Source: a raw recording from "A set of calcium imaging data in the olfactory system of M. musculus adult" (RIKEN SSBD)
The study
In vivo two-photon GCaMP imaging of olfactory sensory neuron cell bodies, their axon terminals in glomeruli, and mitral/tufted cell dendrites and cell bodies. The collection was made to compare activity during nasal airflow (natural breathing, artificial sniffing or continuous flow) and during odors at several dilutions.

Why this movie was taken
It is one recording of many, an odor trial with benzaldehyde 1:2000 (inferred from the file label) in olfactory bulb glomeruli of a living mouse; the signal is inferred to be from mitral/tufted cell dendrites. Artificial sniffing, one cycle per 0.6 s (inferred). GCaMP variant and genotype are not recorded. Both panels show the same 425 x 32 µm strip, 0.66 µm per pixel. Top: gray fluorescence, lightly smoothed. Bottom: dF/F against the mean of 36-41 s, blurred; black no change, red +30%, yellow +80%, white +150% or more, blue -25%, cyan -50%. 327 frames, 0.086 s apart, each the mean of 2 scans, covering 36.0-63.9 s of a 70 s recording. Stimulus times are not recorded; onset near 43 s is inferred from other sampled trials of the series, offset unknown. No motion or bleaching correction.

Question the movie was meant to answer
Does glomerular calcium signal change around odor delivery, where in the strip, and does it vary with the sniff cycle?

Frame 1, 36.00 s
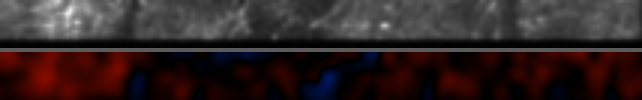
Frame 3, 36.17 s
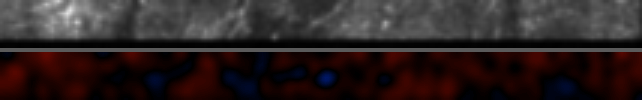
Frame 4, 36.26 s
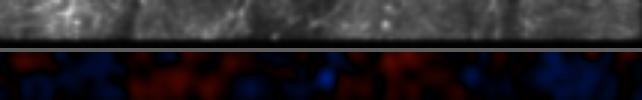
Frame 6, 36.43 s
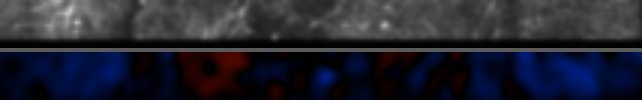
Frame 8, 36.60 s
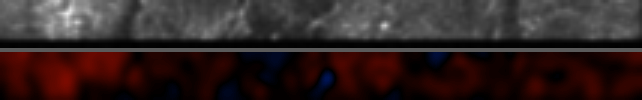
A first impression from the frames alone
Odor onset shifts one glomerulus's sniff phase by about 0.2 s while another keeps its phase. Seen: before odor the two ends peak within about 0.03 s of each other. From the first odor sniffs the end glomerulus peaks about 0.2 s ahead, roughly a third of a 0.6 s cycle, and the lead holds for many cycles while its swing roughly doubles. In the separate airflow trial the two ends stay together, so stronger flow alone is an unlikely cause. Known: mitral cells can advance in phase when excited by odor (PMC7378796). Inference: ligand-driven spiking in this receptor's axons may begin at another point of the sniff than mechanical drive, so one glomerulus would multiplex airflow and odor by phase. Faster recruitment by a stronger input, or GCaMP kinetics at a different calcium level, could account for part of the lead.

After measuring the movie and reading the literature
Odor shifts one glomerulus's sniff timing; airflow doesn't
In one odor trial in a mouse olfactory bulb, benzaldehyde made one glomerulus peak about 0.14 s earlier in every artificial sniff while the opposite end of the strip peaked slightly later, and a flow-only trial on the same strip moved both by only about 0.02 s; this odor-driven phase shift is, by a later paper's summary, a main published result of the study these data most likely come from.

Missing first: there is no blank-odor trial, airflow log, second odor trial or axon recording, so the cause is not tested.

Each artificial sniff, every 0.6 s, makes calcium rise and fall in most of this strip even without odor. The first reader proposed that benzaldehyde moves one glomerulus to an earlier point in the sniff. In this one trial it does. Before odor the left and right ends peak within 0.02 s of each other; from the first odor sniffs the left leads by 0.20 s, growing to 0.25 s, and its swing doubles. All 18 odor cycles lie outside the range of the 12 baseline cycles. All 12 blocks of the left glomerulus advance, by 0.126-0.170 s. Troughs, steepest rise and deconvolved traces agree.

Two corrections. The right end slips 0.05-0.07 s later, supplying about 30% of the lead. And the advance is not general: of seven territories two clearly advance, one does so weakly, two are delayed, one does not move and one cannot be timed. One of the delayed ones was excited to +145%.

In the flow trial on the same strip both ends rise, yet their lag stays below 0.03 s. At the same mean calcium the left glomerulus peaks at 0.50 s under odor and 0.066 s under flow, though only three flow cycles reach those levels. Indicator kinetics, with a realistic effect of about 0.05 s, are therefore a poor explanation. Neither frame averaging nor the slow response creates the shift. The flow trial did not match the odor's full drive, especially in the middle territory, so stronger input may still help at onset, as in mitral cells.

My reading is that odor-driven input dominates at another point of the sniff than airflow-driven input. Whether that begins in receptor axons or in bulb inhibition is inference.

The reader's window missed a second event. Near 55.5 s, probably odor offset, the two advancing territories move to about half a cycle from baseline, and the left one stays there to the end of the excerpt. The other territories do not invert. Lingering odorant is a simple candidate; small after-odor transients have been ascribed to incomplete clearance.

The main effect is not new. The design matches Iwata, Kiyonari and Imai 2017, which I could not open. The nearest paper I opened summarises it as finding phase unchanged across airflow rates and shifted by odors. Only the offset state is left, from one trial, and it may be in the unread source.

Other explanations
1. GCaMP kinetics at another calcium level. A first-order filter delays at most 0.15 s at this frequency and tau 0.5 to 0.1 s changes timing by 0.055 s; the phase difference persists at matched mean calcium (few flow cycles). <5% as main cause.
2. Faster recruitment by stronger input (PMC7378796). Possible at onset, but A and D advance further as the response declines, B does not advance despite +145%, and matched levels differ in phase. Drive strength itself was not matched. About 20% as main cause.
3. Pump or valve timing. H has no comparable jump at onset or offset and territories move in opposite directions. <5% for the relative lead; H's own 0.05-0.07 s delay could include a common change. A blank trial is missing.
4. Motion, averaging, saturation, fit bias. Excluded as main cause by; <3%.
5. A fixed mechanical rhythm plus an odor rhythm. Compatible with the best explanation, not tested directly; D had little baseline rhythm (0.03) yet shows similar phases. About 30% as a contribution.
6. Odor-driven inhibition in the bulb reshaping the cycle. Not testable here; about 30% as main cause.

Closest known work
Nearest opened: PMC12506969 (opened in part). It summarises Iwata et al. 2017: odor shifts phase, airflow rate does not. Same effect, probably the same data; its own work is airflow discrimination. Left as new after it: only the half-cycle state after presumed odor offset, not mentioned in the passages read.
Iwata et al. 2017: not opened.
PMC7378796 (opened in part): putative mitral cells advance from 268.6 to 206.7 ms after inhalation under excitatory odor, putative tufted cells do not. Same direction; smaller (62 ms), single-cell spikes, no flow control in the parts read.
PMC6597857 (opened in part): artificial inhalation, mitral/tufted calcium; small transients just after odor ascribed to incomplete clearance. No phase inversion in the passages read.
PMC8059884 (opened in part): glomerulus- and odorant-specific latencies of input; no airflow phase comparison in the passages read.
PMC3027679 (opened in part): nasal flow rate reorganises rat bulb odor responses.
PMC4672005 (opened in part): measures how concentration and adaptation change mitral/tufted latency, in awake mice.

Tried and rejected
Tested as causes of the lead and rejected: peak shape, saturation, motion, kinetics and cycle noise, frequency mismatch, fit bias from the slow response, frame averaging, and mean calcium level. Rejected: that the other end strictly keeps its phase, and my own earlier wording that excited territories in general advance, because B does not. Ten searches found no open copy of the likely source and, in titles and abstracts, no post-offset phase inversion.

